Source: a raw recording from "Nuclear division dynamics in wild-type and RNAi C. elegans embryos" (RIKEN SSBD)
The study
A collection of 3D time-lapse DIC recordings of early C. elegans embryos, either wild type (N2) or with one gene silenced by RNAi, made to measure nuclear division dynamics.

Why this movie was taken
It is one recording of many, not chosen for what it shows, so it may be uneventful. It shows one embryo after RNAi of rnp-4 (R07E5.14); the same record also holds another rnp-4 RNAi movie and wild-type movies. Imaging is label-free DIC, so there is no fluorescent marker: contrast comes from differences in refractive index. The six panels are six focal planes of the same embryo, 3.5 µm apart, in reading order; a nucleus can pass from one panel to the next, and anything between or beyond these planes may be missed. Scale 0.158 µm per pixel. 180 frames, 40 s apart, from 0 to 119.3 min; time zero is the start of recording, and time since fertilisation is not recorded. Anterior is not marked. Each frame was shrunk and divided by its median brightness, so overall brightness changes over time cannot be interpreted. 24 frames are missing from this copy and are black.

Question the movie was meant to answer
When and where do nuclei divide in the early embryo when rnp-4 is silenced, and does this differ from wild type?

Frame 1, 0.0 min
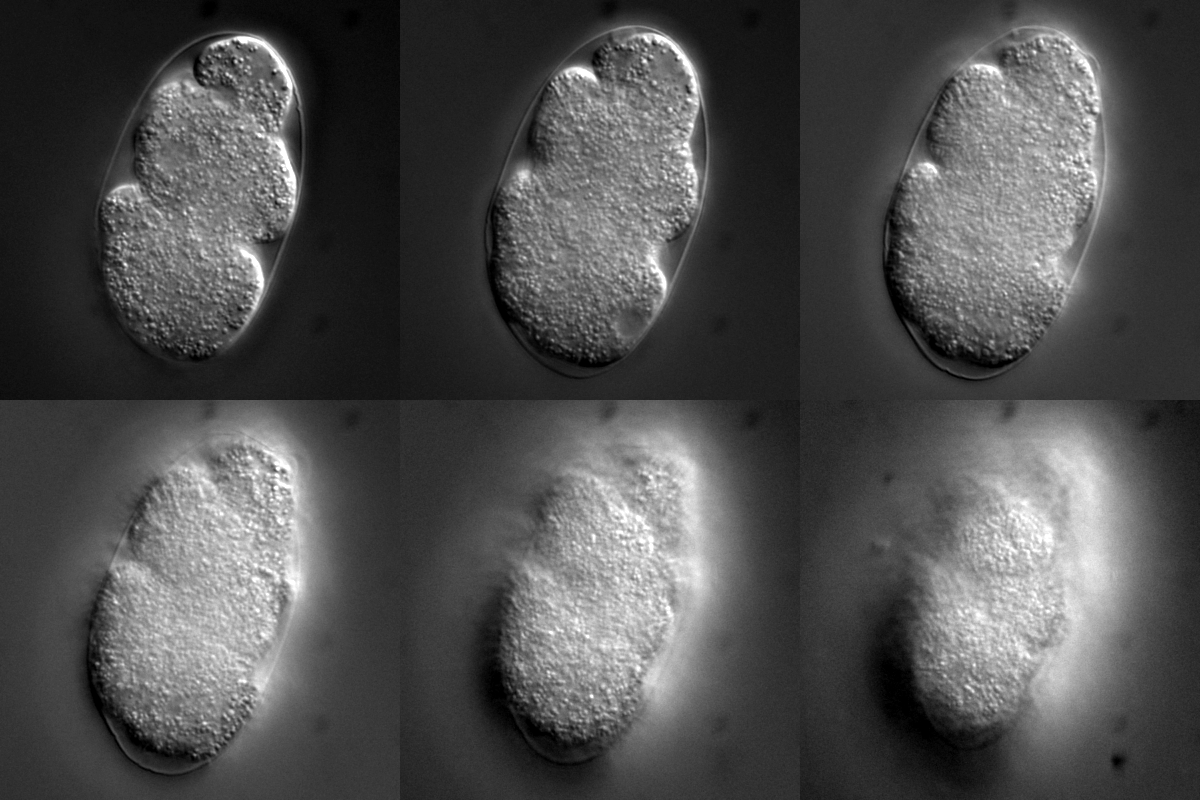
This is a *C. elegans* embryo inside its eggshell, its cytoplasm packed with yolk and lipid granules. Nuclei exclude these granules, so in DIC they appear as smooth discs. Normally, after meiosis, the sperm centrosome cues actomyosin to flow toward the future anterior and PAR proteins polarise the cortex. The pronuclei then meet, and the first spindle divides the zygote into a larger AB and a smaller P1, which divide asynchronously.

rnp-4 encodes the Y14/RBM8A homologue, a core exon junction complex protein that binds spliced mRNAs. Because early divisions run largely on maternal products, RNAi could disturb them indirectly, through mRNAs made or processed in the mother's germline. The experiment asks whether this alters division timing or position.

The embryo is probably still a one-cell zygote whose cortex is contracting strongly. Deep indentations split its outline into lobes, but granular cytoplasm runs on between them without a clear internal membrane. Cortical ruffling and pseudocleavage also occur in wild type, so depth alone does not show an RNAi effect. One smooth disc beside the cortex near one end is probably a pronucleus; its parental origin is unclear. No second nucleus or spindle is convincing, though either could lie between planes. Already-cleaved cells remain a less likely alternative, testable by whether the furrows relax.

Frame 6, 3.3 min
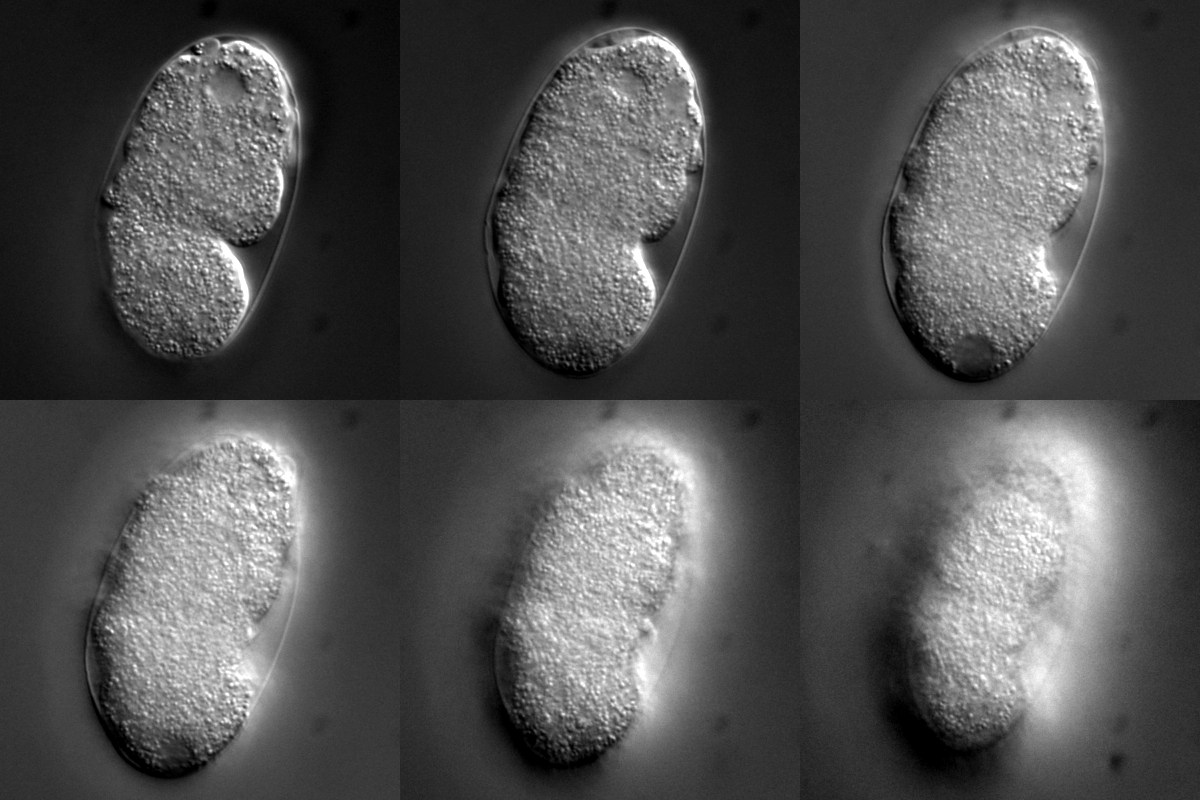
The embryo is a one-cell zygote in its polarising, pseudocleavage phase: most of the deep lobes at 0 min smoothed out within about two minutes, so they were contractions of one cortex, not cell boundaries. A single furrow then deepened again near mid-length, mostly on one side, with cytoplasm still continuous beside it. This is probably pseudocleavage.

Two pronuclei now sit at opposite ends. The one seen at the start slid along the cortex to the tip of its pole while moving one focal plane deeper; the other came into view at the far end by 1.3 min. The first is probably paternal, marking the posterior, because its end is smooth and small bodies, possibly polar bodies, lie beside the other.

In wild type, cortical flow away from the sperm centrosome drives cytoplasm back towards the posterior, which can carry an off-pole male pronucleus to the tip; the same probably happens here. Neither pronucleus has yet set out for the other.

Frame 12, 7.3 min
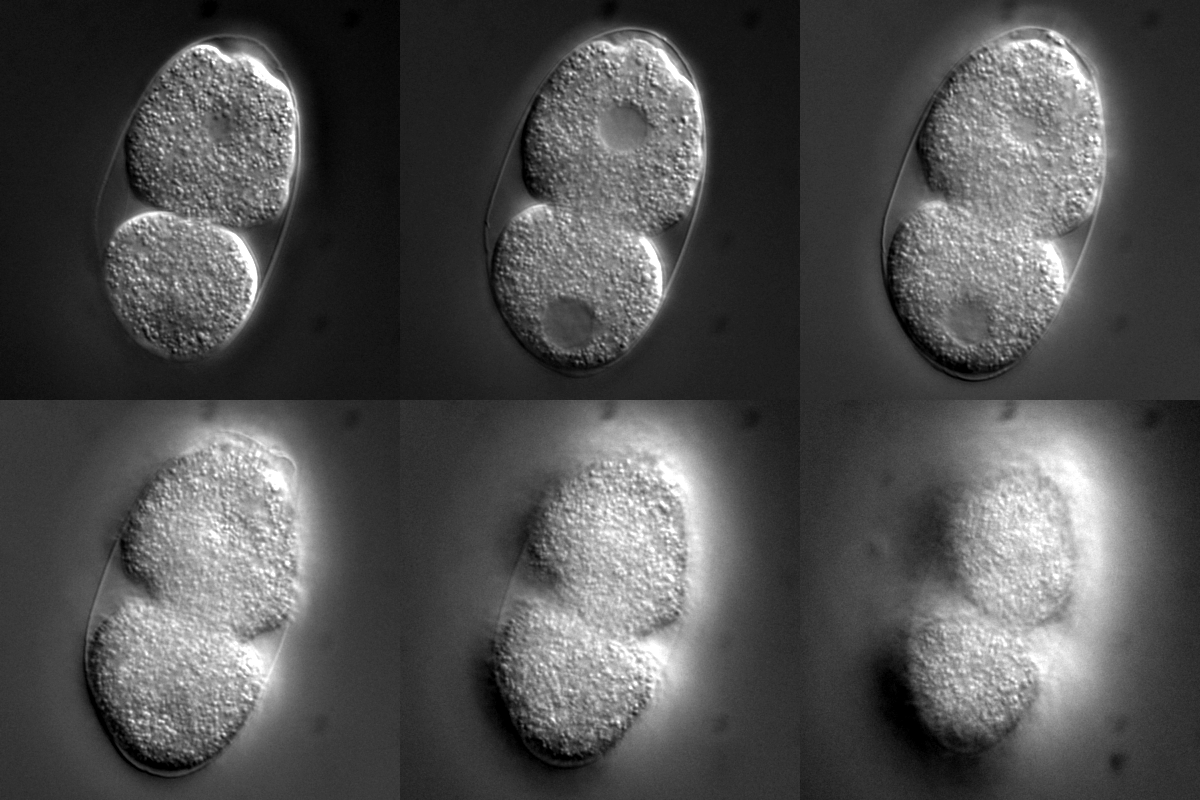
The zygote is at peak pseudocleavage. Its furrow, earlier strongest on one side, now cuts in from both sides and looks complete in the shallowest plane, yet granular cytoplasm still joins the halves through a broad neck in the middle planes. With both pronuclei intact and no spindle visible, this is cortical actomyosin contraction, not cytokinesis. It is deep, but one embryo cannot show whether rnp-4 RNAi is responsible.

Both pronuclei have started inward, gradually and without a fast phase: the presumed maternal one from its pole, the presumed paternal one off the opposite tip and into a shallower plane. In wild type, dynein draws the maternal pronucleus along microtubules from the sperm asters; the same probably operates here. They still occupy opposite halves. Both look larger, probably swelling by nuclear import, though better centring in focus contributes.

The presumed anterior cortex smoothed, then ruffled again by 7.3 min, while the opposite pole stayed smooth, supporting the assigned polarity.

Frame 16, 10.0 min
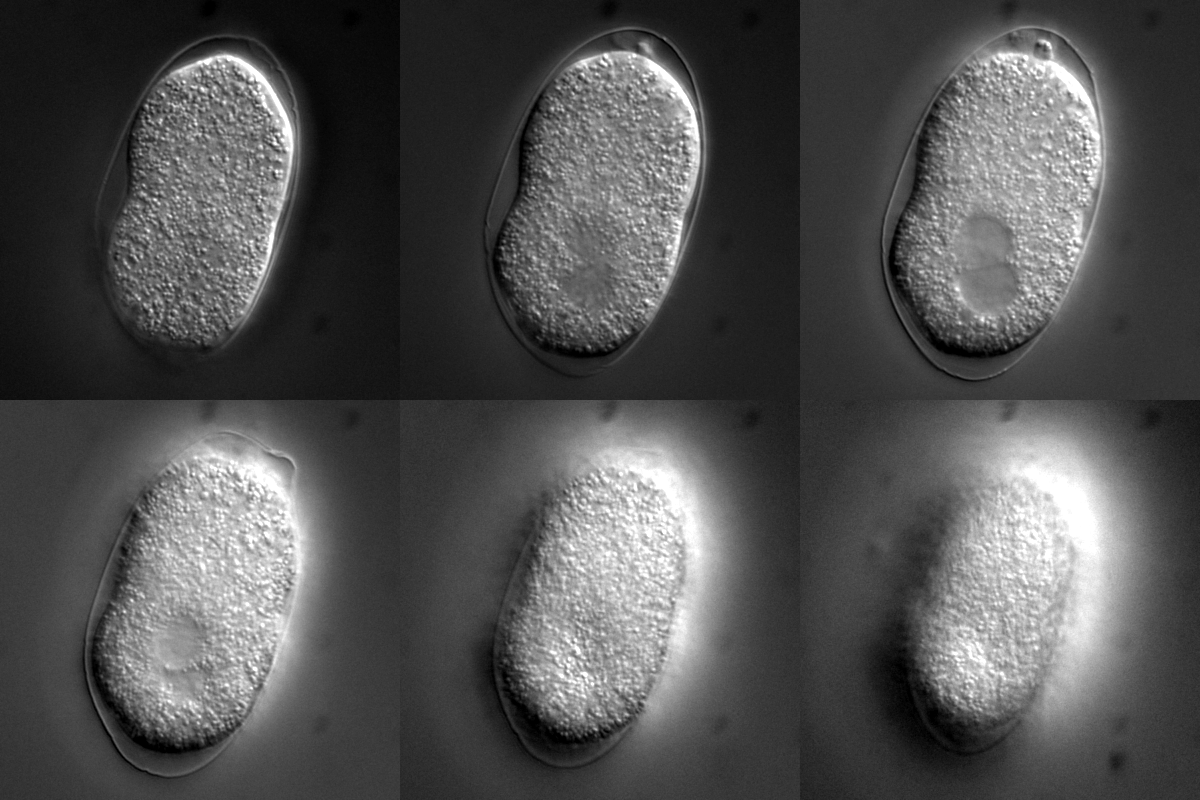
The two pronuclei have met in the presumed posterior half, completing the approach begun before 7.3 min. The presumed maternal one moved only 3–4 µm per 40 s until 8.7 min, then crossed about 13 µm in the next 40 s, passing through the pseudocleavage neck, while the other moved only about 2 µm and about one plane deeper. This asymmetry supports their parental assignment. In wild type, capture by sperm-aster microtubules lets dynein reel in the maternal pronucleus at increasing speed; that probably happened here.

By 10.0 min they press together across a flat interface, their envelopes apparently intact and still separate. A faint radial granule pattern beside the junction may be an aster. Centration and rotation should follow, but neither is evident yet.

The furrow stayed deep until 8.7 min, then relaxed to a shallow dent by 10.0 min while anterior ruffles smoothed, consistent with falling cortical contractility. That confirms pseudocleavage rather than division. Meeting posteriorly resembles wild type, so no pronuclear migration defect is evident.

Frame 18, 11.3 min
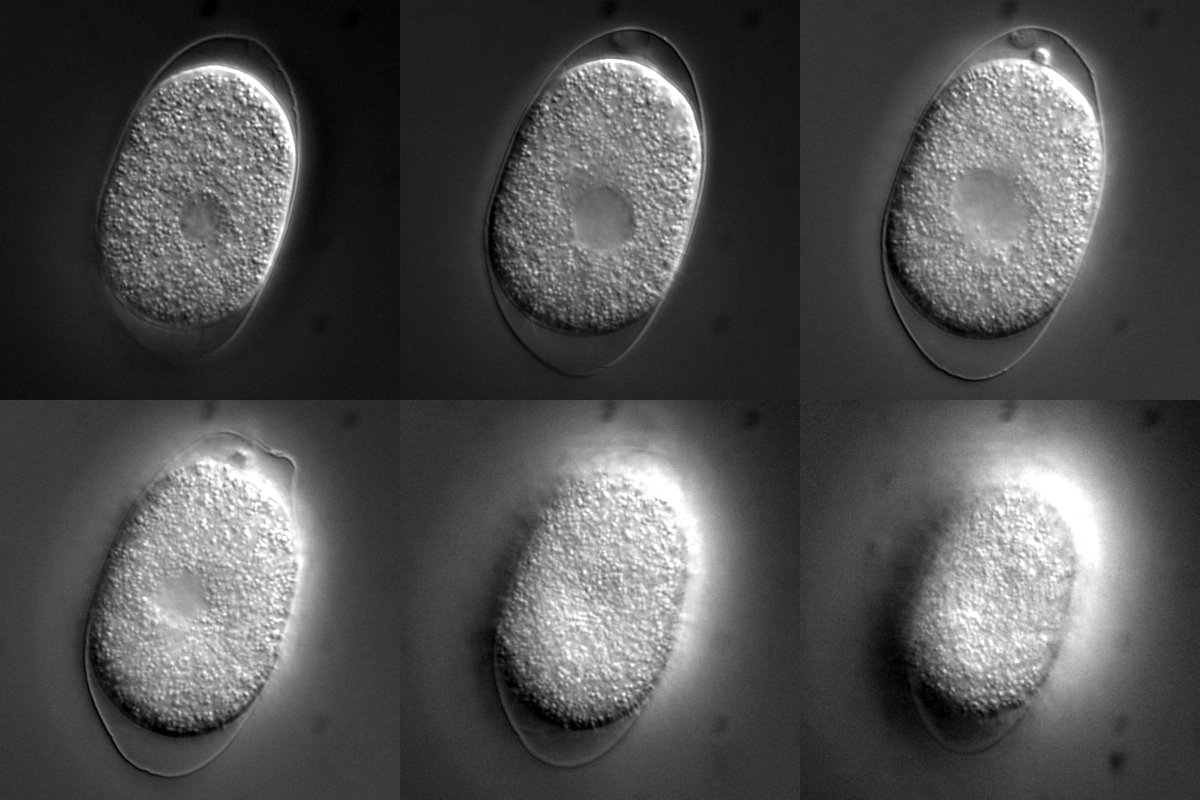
The joined pronuclei are centring and rotating together, setting the axis for the first spindle. Within 80 s the pair moved from the posterior half to near mid-cell, roughly 7 µm toward the anterior. It also swung in depth: the presumed paternal pronucleus rose into the shallowest planes while the maternal one settled deeper, so the two no longer line up along the long axis. The turn was under way by 10.7 min and further along at 11.3 min.

In wild type, the centrosomes flank the junction crosswise, and dynein pulling on their microtubules centres the complex and turns them onto the anterior–posterior axis. The turn of the pair is what that would produce, although the centrosomes themselves are not resolved. The pronuclear outlines persist, with no spindle, so mitosis is not yet evident.

The pseudocleavage furrow has vanished, and the cortex is smooth. The zygote rounded and shortened, mainly by withdrawing from the posterior eggshell, consistent with cortical relaxation. Centration and rotation therefore look intact after rnp-4 RNAi.

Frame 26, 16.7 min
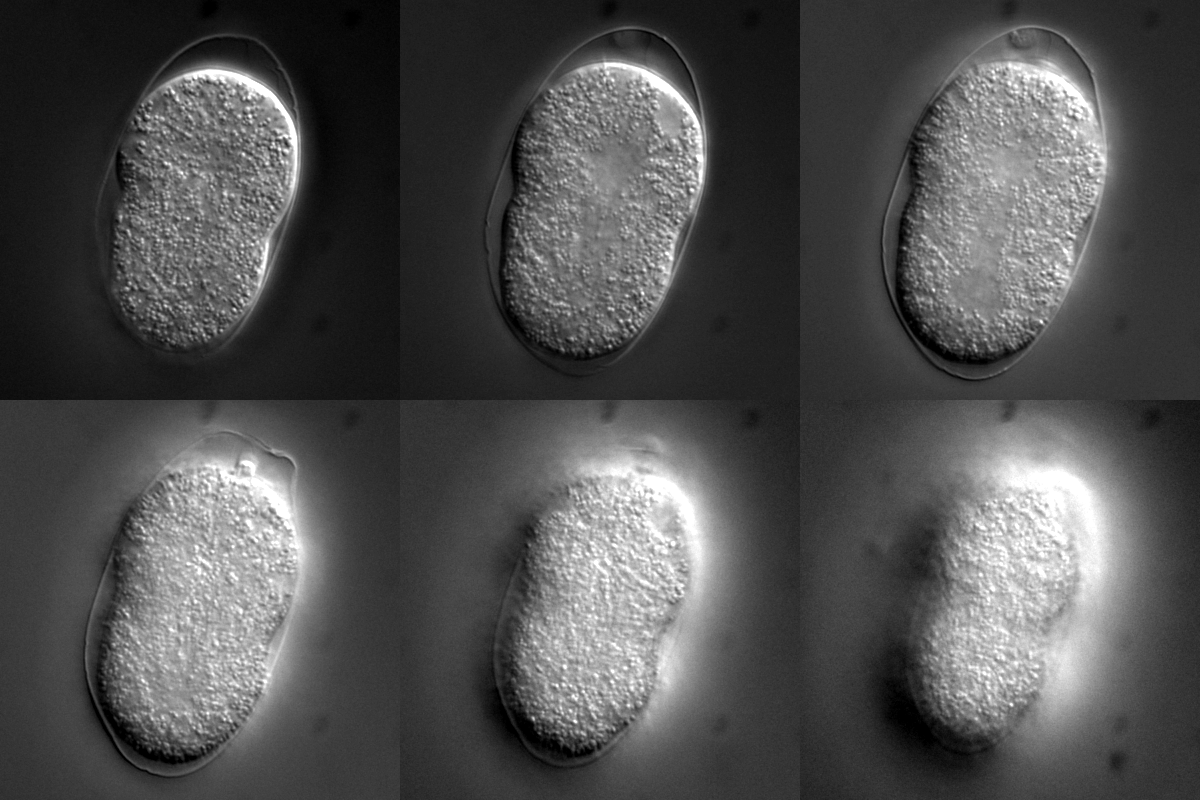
The zygote has gone through mitosis and begun its first cytokinesis. Both pronuclear outlines were still visible at 12.0 min but gone by 14.0 min, so their envelopes broke down between those times. A blurred granule-poor zone then ran along the long axis, probably the spindle; its alignment shows that rotation finished.

By 16.7 min two granule-poor areas with radiating granules lie far apart on that axis. These are probably the spindle asters in anaphase, the posterior one nearer its cell end. In wild type, stronger dynein pulling at the posterior cortex displaces the spindle this way. The chromosomes are not resolved.

A slight dent at 16.0 min became an indentation on both sides within 40 s, also dividing the deepest plane into lobes. In wild type, asters and midzone activate RhoA to build this contractile ring. Unlike pseudocleavage, this furrow crosses between separated asters. As it squeezes, the zygote lengthens towards the posterior eggshell. Mitotic entry and furrow onset therefore still occur after rnp-4 RNAi.

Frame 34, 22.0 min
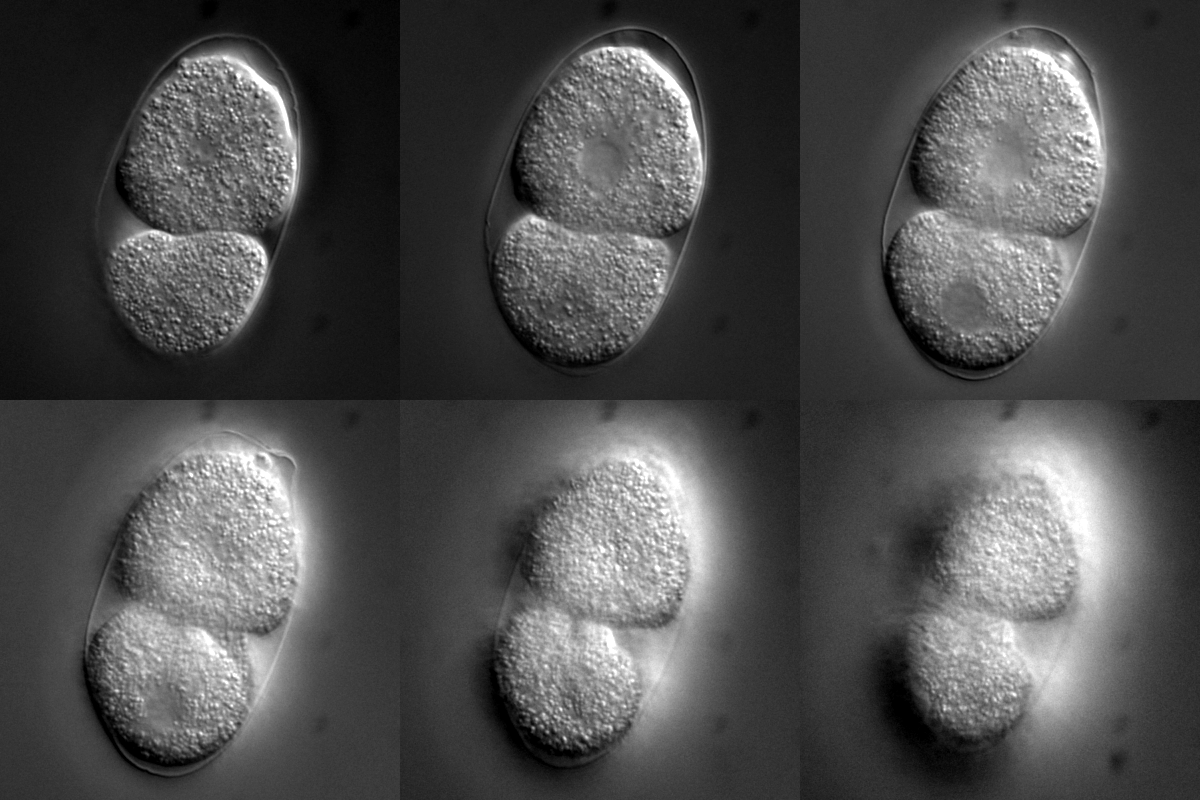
The embryo has completed its first unequal division and both daughters are in early interphase. The furrow deepened sharply between 16.7 and 17.3 min and appeared to separate the cells in all planes by 18.7 min. The larger daughter is AB and the smaller P1, supporting the polarity assigned earlier.

During telophase, P1's granule-poor aster region spread into a transverse band on the far side from the furrow. In wild type, strong posterior cortical pulling flattens and breaks up this centrosome; the same probably happens here.

Nuclei then re-formed close to the new boundary, clear in P1 by 19.3 min and in AB by 20.0 min. By 22.0 min both had enlarged, probably through nuclear import, and moved inward, AB's also into a shallower plane. Granules radiate around AB's nuclear region, so microtubules probably help centre it.

AB briefly pointed into the anterior eggshell gap, then rounded and bulged against P1, suggesting continuing cortical tension. Spindle asymmetry and nuclear reassembly therefore look intact after rnp-4 RNAi.

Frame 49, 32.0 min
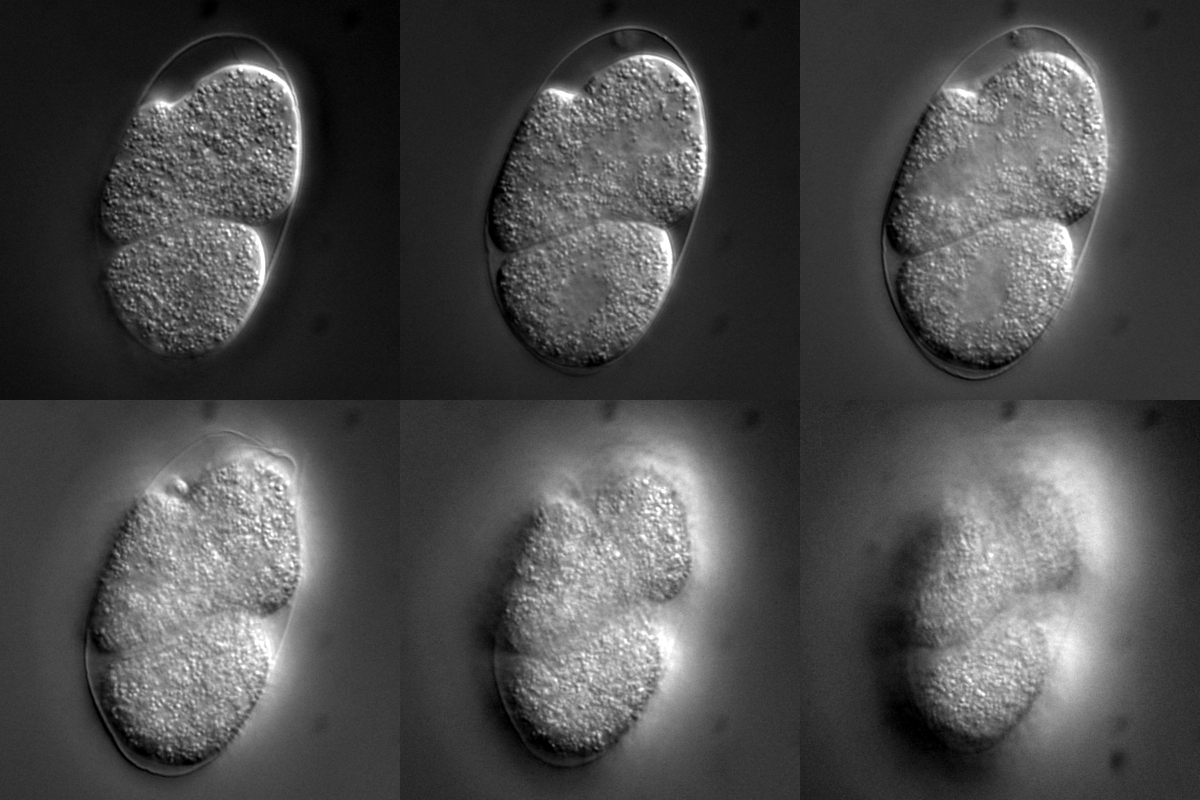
AB is dividing ahead of P1, so the asynchrony expected of these unequal sisters persists after rnp-4 RNAi. AB's nuclear outline was present at 28.7 min but lost by 30.7, bracketing its envelope breakdown. By 32.0 min a furrow cuts in from its anterior surface between two granule-poor, probably spindle-pole, regions, though cytoplasm still joins the halves in middle planes. The division is roughly transverse but tilted: one half lies further anterior, probably future ABa, the other beside P1, probably ABp. In wild type, eggshell confinement skews the elongating AB spindle, helping set the dorsoventral axis.

P1's nucleus enlarged near the posterior, then moved back to mid-cell between 26.7 and 28.7 min. In wild type, dynein-dependent centrosome rotation accompanies such movement; centrosomes are unresolved here. Its sharp outline disappeared between 30.7 and 32.0 min, leaving a clear zone elongated roughly anterior–posterior, suggesting envelope breakdown and a correctly oriented spindle. Judging the length of the lag needs matched wild-type timing.

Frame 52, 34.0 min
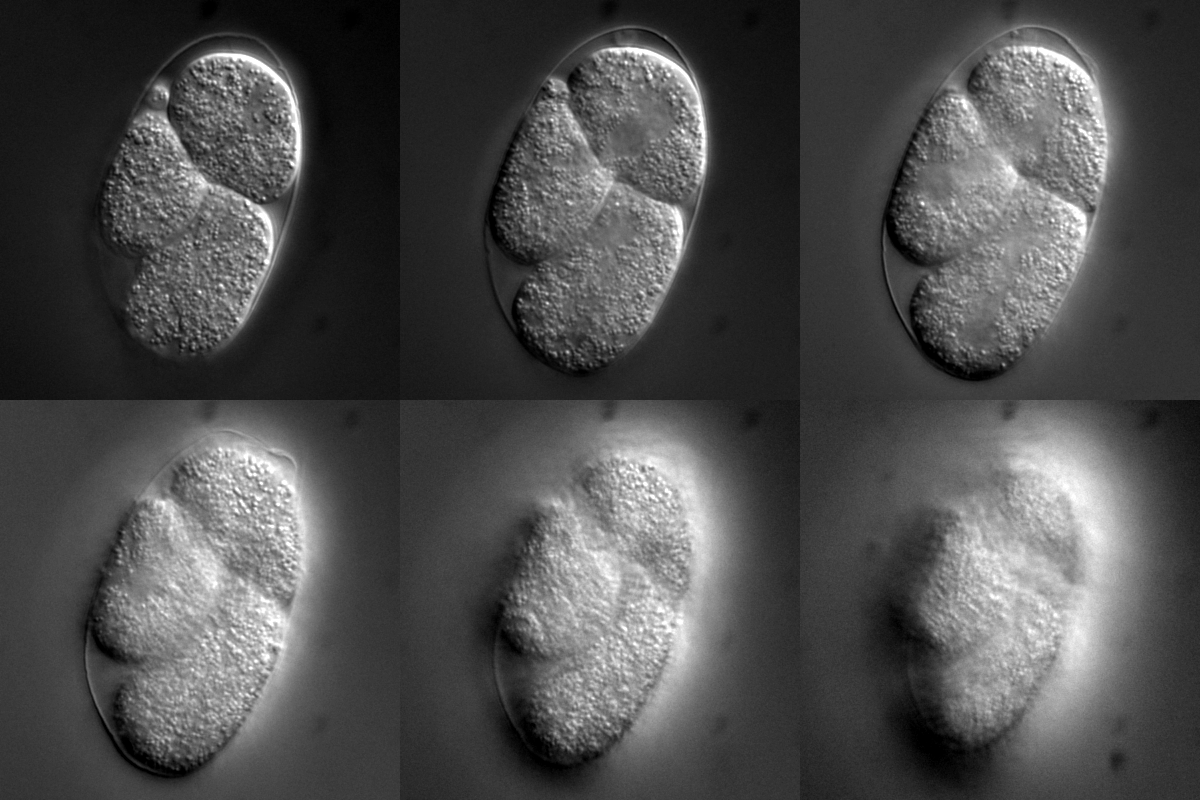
AB has finished dividing and P1 is in anaphase, so the embryo is settling into its four-cell arrangement. The AB furrow deepened between 32.0 and 33.3 min, and by 34.0 min a boundary separates ABa from ABp in nearly all planes. Each daughter holds a diffuse granule-poor region without a sharp outline, so nuclei have not clearly re-formed.

P1's clear zone lengthened by 33.3 min and by 34.0 min had become two separated areas near the cell's anterior and posterior ends, probably the spindle poles. The spindle thus runs roughly anterior–posterior, supporting a successful rotation. No convincing cleavage furrow is visible yet.

As P1 elongates, its anterior end pushes alongside ABp to touch ABa, while ABp slants along the opposite side. In wild type this skew gives the rhomboid in which EMS contacts ABa and marks the ventral side, with ABp dorsal. The same arrangement is probably forming here, so no spatial defect is evident after rnp-4 RNAi.

